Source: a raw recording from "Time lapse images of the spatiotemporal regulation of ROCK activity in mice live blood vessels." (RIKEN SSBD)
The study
Subcutaneous arterioles of living mice were imaged by two-photon microscopy before and after focal laser ablation, a model of vasospasm. Different mice carried FRET biosensors for ROCK, ERK or PKA, or a calcium sensor in smooth muscle; some received drugs.

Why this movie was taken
It is one of several ERK-sensor ablation recordings; no drug is listed. Top: grey, total sensor fluorescence (structure, not activity); blue, second-harmonic signal of collagen or striated muscle. Bottom: FRET/CFP ratio relative to baseline, blue 0.8 through green 1.05 to red 1.3 (higher = more ERK activity), dimmed where signal is weak, grey where a detector saturated. Channel identities are inferred. One optical plane, 145 x 36 µm, 0.284 µm/pixel; 50 frames, 5.01 s apart, 0 to 245 s. Frames 1-10 are baseline; 11-25 are black (no images). Ablation, perhaps more than one shot, is inferred to fall in this pause; imaging resumes at frame 26 (125 s). The sensor is not specific to smooth muscle. Ratios are uncalibrated and unreliable in burned tissue and flowing blood; focus or cell changes can shift them by several percent. Smoothed; no motion or focus correction.

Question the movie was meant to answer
Do the arteriole's shape and the ERK sensor ratio differ before and after laser ablation, and if so, where and when?

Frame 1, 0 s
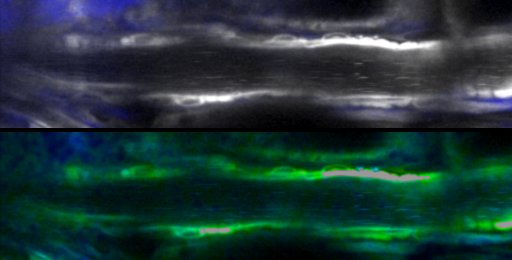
This is a living arteriole cut lengthwise: two walls flank a blood-filled lumen about 14-15 µm wide in this plane. In arterioles generally, flat endothelial cells line the lumen, and smooth muscle cells wrap around them and set the calibre. Calcium-dependent myosin phosphorylation drives their contraction, and ROCK sustains it by restraining myosin phosphatase. ERK sits in a growth-factor, stress and injury pathway that may also modulate contraction, but it is not the basic trigger. Focal ablation will test whether local injury narrows the vessel and whether ERK activity changes with it, near the wound or farther along.

For now the vessel is open and perfused. Its walls run roughly parallel with no focal constriction, and short streaks along the lumen are probably sensor-bearing blood cells sweeping past during the scan. The scalloped outer edge of the brightest wall segment and the small oval profiles beside it are probably mural cells seen in section, though the sensor cannot separate muscle from endothelium. Collagen or striated muscle lies in the surrounding tissue.

Readable wall sits near a ratio of 1, as expected because this frame belongs to the baseline; it does not reveal absolute ERK activity. The brightest wall segments saturate the detector, so ERK cannot be read there.

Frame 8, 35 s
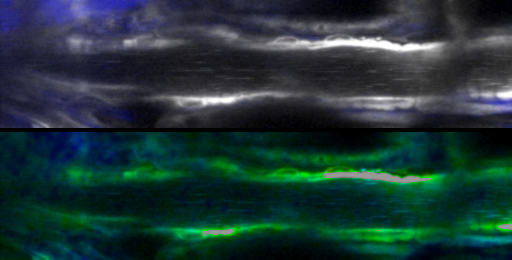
The arteriole holds a steady calibre over these 35 seconds of baseline. The two walls keep their spacing while both shift slowly in the same direction, by less than a micrometre in all. The shift builds up steadily from frame to frame, so it is probably slow drift of tissue or stage; breathing or pulse would move the walls back and forth, and constriction would bring them toward each other. The smooth muscle is therefore probably holding a steady tone, with no spontaneous constriction or dilation visible in this window. The short streaks in the lumen change from frame to frame, so blood probably continues to flow.

The ERK sensor ratio in readable wall also stays close to baseline, with no spreading or sustained rise. Small changes along the oval mural-cell profiles and the edges of the saturated segments are no larger than the flicker between frames, and movement of the wall through the plane could produce them. This quiet period gives the reference for both calibre and ratio: imaging alone has not visibly provoked either response so far.

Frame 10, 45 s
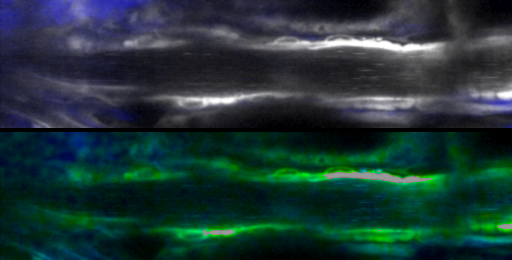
The arteriole reaches the end of its baseline with its tone unchanged. The two walls keep the same spacing and outline, and the oval mural-cell profiles along the brightest wall segment hold their shape. Over 45 s, then, the smooth muscle has shown neither a visible contraction nor a relaxation. Fresh streaks still cross the lumen in each frame, so blood is probably still flowing.

The ERK sensor ratio also stays near baseline in readable wall. A slight rise beside the saturated segment at 40 s is gone by 45 s, too brief and too close to saturated signal to count as ERK activation. This is the last image before the recording pause in which ablation is inferred to fall. A lasting narrowing, or a sustained ratio change in unburned wall, would stand out against this steady state, though the 80 s gap will hide how either one began.

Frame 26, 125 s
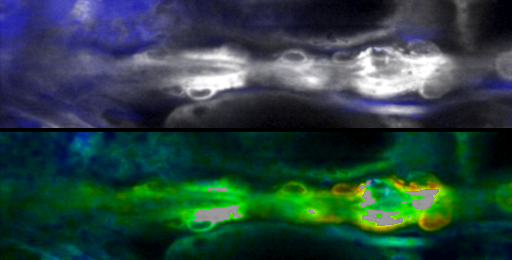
During the pause the arteriole constricts hard. The two walls have drawn together until no open lumen or blood-cell streak can be resolved, so flow here has probably stopped or nearly stopped. On one side the wall has pulled away from tissue that stays close to its place; on the other, the perivascular layer has been carried about 4 µm inward with the wall. Walls converging from both sides argue for active contraction over simple drift, although tissue and plane have also shifted and a cut that grazes the wall could exaggerate the closure. Mural cells now bulge outward as rounded ovals, probably because shortened muscle crowds their nuclei. Injury-driven calcium entry and myosin activation, perhaps sustained by ROCK, could do this, but neither is measured here.

The ragged segment with a mottled core, wider than the pinched vessel on either side, is probably the ablation site. The ERK sensor ratio is clearly raised along its rim, to about 1.2, and in adjoining rounded profiles, probably including an oval mural cell that sat at baseline level before the pause. The core reads low and partly saturated, so burned tissue, or blood cells packed into it, cannot be interpreted. The constricted segment farther along stays near baseline or only slightly above, so strong narrowing there does not coincide with an equally strong ERK rise.

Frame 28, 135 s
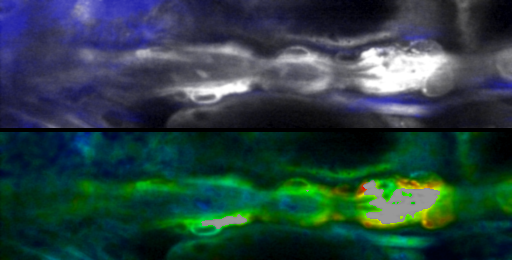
Part of the arteriole is reopening while the segment at the wound stays tightly closed. An oval lumen starts to part within the middle segment by 130 s, and by 135 s the walls of the segment farther along have also separated, with bright bodies between them that are probably blood cells. The mural cell bulging from that wall flattens and shifts slightly outward, as expected if muscle yields and is stretched again. Blood pressure pushing open partly relaxing muscle is the likely cause. Surrounding tissue stays nearly in place, arguing against drift alone, though the plane may now cut the vessel nearer its middle. Narrow waists remain between the segments and beside the wound, so relaxation is uneven.

The ERK sensor ratio stays raised around the wound rim and in the rounded body at its far end; the core is now mostly saturated. The rounded mural cell at the neck behaves differently: its sensor dims and its ratio falls from about 1.15 to 1.07 within 10 s, so a damaged cell may be losing sensor or leaving the plane. Reopened wall remains near baseline. The low ratio between the walls probably reflects blood replacing wall in the plane, not ERK falling within muscle.

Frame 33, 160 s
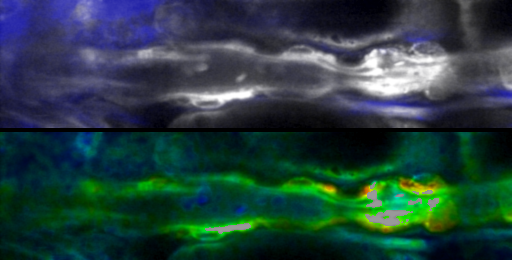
The arteriole is relaxing toward the wound from both directions, but the neck beside the injury holds. The waist between the two reopened segments gives way by 140-145 s, joining them into one lumen. On the other side of the wound the vessel also broadens, from about 6 to 10 µm, mostly by 150 s, though its lumen is unclear in this plane. Afterward, widening slows: the far segment reaches roughly 10-11 µm, still short of baseline, while the lumen tapers into the pinched neck. Probably muscle tone is falling and pressure is stretching the wall, while sustained contraction, swelling or heat-stiffened tissue keeps the neck narrow. Blood cells change position in every frame, so blood enters the reopened lumen, but through-flow past the wound is unproven.

The ERK sensor ratio remains raised along the wound rim, although its raised area shrinks by nearly a third. The rounded mural cell at the neck returns to a ratio near baseline as its signal fades, leaving a dark gap by about 145 s. A small patch of wall at the shoulder of the neck instead becomes distinctly high from about 145 s and stays so, perhaps a stressed mural cell, though wall moving into the plane could contribute. Most relaxing wall stays near baseline. The core is less saturated, but its now-readable ratio does not show ERK recovery, nor do shifts within the lumen report muscle.

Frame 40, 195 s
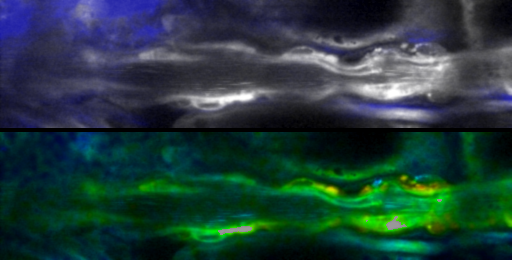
Blood flow through the wound probably restarts here. Until 170 s, blood cells in the reopened segment appear as discrete rounded bodies, so they are moving slowly or nearly stalled beside the tight neck. At 175 s they abruptly become long, thin streaks, the mark of cells moving fast relative to the scan, and similar streaks already cross the injured segment; by 190 s they run unbroken through the neck. The switch within one frame interval supports through-flow. The neck has parted into a channel only about 2 µm wide, while the relaxed segment widens little. Falling muscle tone, pressure or a dislodged plug could all have opened it.

The wound core loses brightness and saturation as the channel appears, probably because moving blood replaces collapsed wall, debris or packed blood cells. Small round bodies at its outer edge may be blebs from damaged cells, but similar low-ratio bodies lay along this wall before the pause.

The raised ERK sensor area roughly halves by 195 s. The lower rim returns close to baseline and the left and upper rims weaken, while the neck-shoulder patch stays near 1.2. Cells may be recovering, losing sensor or leaving the plane. The lumen's low ratio rebounds in the same frame as the streaks appear, so it tracks blood movement, not muscle ERK.

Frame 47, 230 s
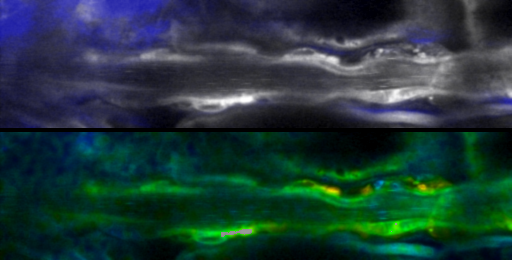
The arteriole now reopens mostly in the injured segment itself. Its lower wall thins from a thick wedge bulging into the lumen to a slim band with a sharp inner edge, mainly after 210 s. Blood-cell streaks reach farther through the segment, and the neck about doubles, from 2 to 4 µm, which should ease flow strongly because resistance falls steeply with calibre. Flow and pressure are probably pushing the collapsed wall outward as residual muscle tone falls, though swelling may also be subsiding or the plane moving deeper into the lumen. The previously relaxed segment gains little calibre. The upper wall at the neck still folds inward, so recovery there is incomplete. An oblique band across the far end of the injured segment is probably obliquely cut wall, which leaves the passage beyond it unresolved.

The ERK sensor ratio stays near 1.2 in the neck-shoulder patch, where frame-to-frame changes have no clear trend. The upper rim continues to retreat: its raised area falls by about half despite a brief brightening at 225 s. The lower rim and the rounded body at the wound's far end are now close to baseline, as is most reopened wall. Local relaxation thus proceeds with a fading rim signal but no matching fall in the shoulder patch.

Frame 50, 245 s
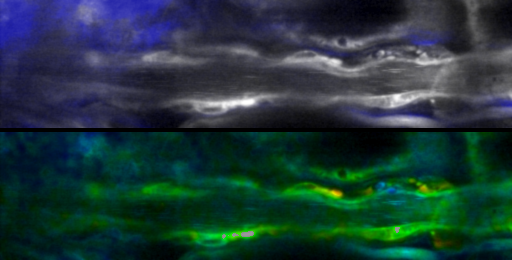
The arteriole keeps opening slowly at the wound, then the recording ends with recovery incomplete. The lower wall of the injured segment slims and settles outward by roughly a micrometre, more than the slight shared shift of other wall, and blood-cell streaks still fill the channel. Opposite it, a thin continuous inner edge of wall comes into view. Pressure is probably still stretching muscle whose tone is falling, although a change of plane could contribute. The upper wall at the neck stays folded inward, leaving the tightest point about 5 µm wide, near 40% of the baseline calibre; persistent contraction, swelling or heat-stiffened tissue could each hold it.

The ERK sensor ratio remains near 1.2 in the neck-shoulder patch, while only remnants of the upper rim are still raised and most wall is near baseline. The small low-ratio bodies between these sites may be damaged cells or blebs, but similar bodies lay on this wall before injury, so they do not show ERK inactivation. A faint raised patch outside the lower wall is too dim to trust.

Overall, the constriction was severe but largely transient. The raised ratio was focal, and its area shrank by nearly 90% from 125 s as the vessel reopened; only the shoulder patch outlasted the relaxation without weakening. This partial overlap does not test causation, and sensor loss or focus change could account for some of the fading.

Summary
An arteriole's calibre reflects smooth muscle tone working against blood pressure. Calcium-driven myosin activity typically sets this tone, with ROCK sustaining it by inhibiting myosin phosphatase [PMC12650322]; ERK responds to stress and injury and may modulate it. From 0 to 45 s this arteriole held a steady lumen of 14-15 µm, its ERK sensor ratio near baseline and blood cells streaking through. After the inferred ablation, hidden in the 50-120 s gap, the vessel at 125 s was shut in this plane, probably by strong muscle contraction, with a ragged wound. Relaxation was uneven: segments away from the wound parted from 130 s and joined by 140-145 s, and the vessel beyond the wound broadened by 150 s, while the neck beside the injury stayed tight. At 175 s slow, rounded blood cells abruptly became streaks that also crossed the injured segment, so flow had probably resumed through a channel about 2 µm wide. The injured segment then reopened, mainly after 210 s. At 245 s the neck remained about 5 µm wide, near 40% of its baseline calibre. The ERK sensor ratio rose around the wound, most extensively at 125 s, then faded from most of the rim as the vessel reopened; a neck-shoulder patch stayed high, and most relaxing wall remained near baseline.

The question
Yes for shape, partly for ratio. Shape clearly differs: parallel walls at 0-45 s, closure at 125 s, reopening away from the wound at 130-145 s, and a still-folded upper wall beside the injury at 245 s. Ratio also differs, but focally: no readable wall is clearly raised at baseline, while at 125 s the wound rim and adjoining rounded profiles reach about 1.2. That raised area roughly halves from 160 to 195 s and is down by nearly 90% at 245 s, when the neck-shoulder patch (raised from about 145 s) and remnants of the upper rim persist. Most distant wall changes little. The gap hides onset and order. Saturation, burning, sensor loss and movement through the plane limit the ratio, and one vessel without an inhibitor cannot show whether ERK influences tone.

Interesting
1. The neck-shoulder patch stays near 1.2 beside the wall that remains folded, while the rest of the rim fades within two minutes. Bursts of ERK activity in mouse epidermis last about 30 min [PMC4337632], so the rim's quick fading may reflect sensor loss or focus as much as ERK shut-off; a rounded mural cell beside the patch dimmed away by about 145 s. One surviving stressed cell might combine ERK activation with lasting contraction. Confidence is moderate for the patch, low for the link. Muscle-specific ERK and calcium sensors, volumetric imaging and a MEK inhibitor would test it.

2. Constriction and reopening are segmental, with narrow waists between wider segments at 135 s. Neighbouring muscle cells may differ in tone or coupling. Confidence is moderate, since a tilted plane could mimic waists. Volumetric calcium imaging with gap-junction block would test it.

3. The bright wound core clears as flow returns at 175 s, whereas in three sister ablation recordings bright aggregates, probably platelets and other blood cells, remain or grow at the wound. A loose plug may have washed out here. Confidence is low, because collapsed wall leaving the plane would look similar. Labelled platelets and volumetric imaging would test it.

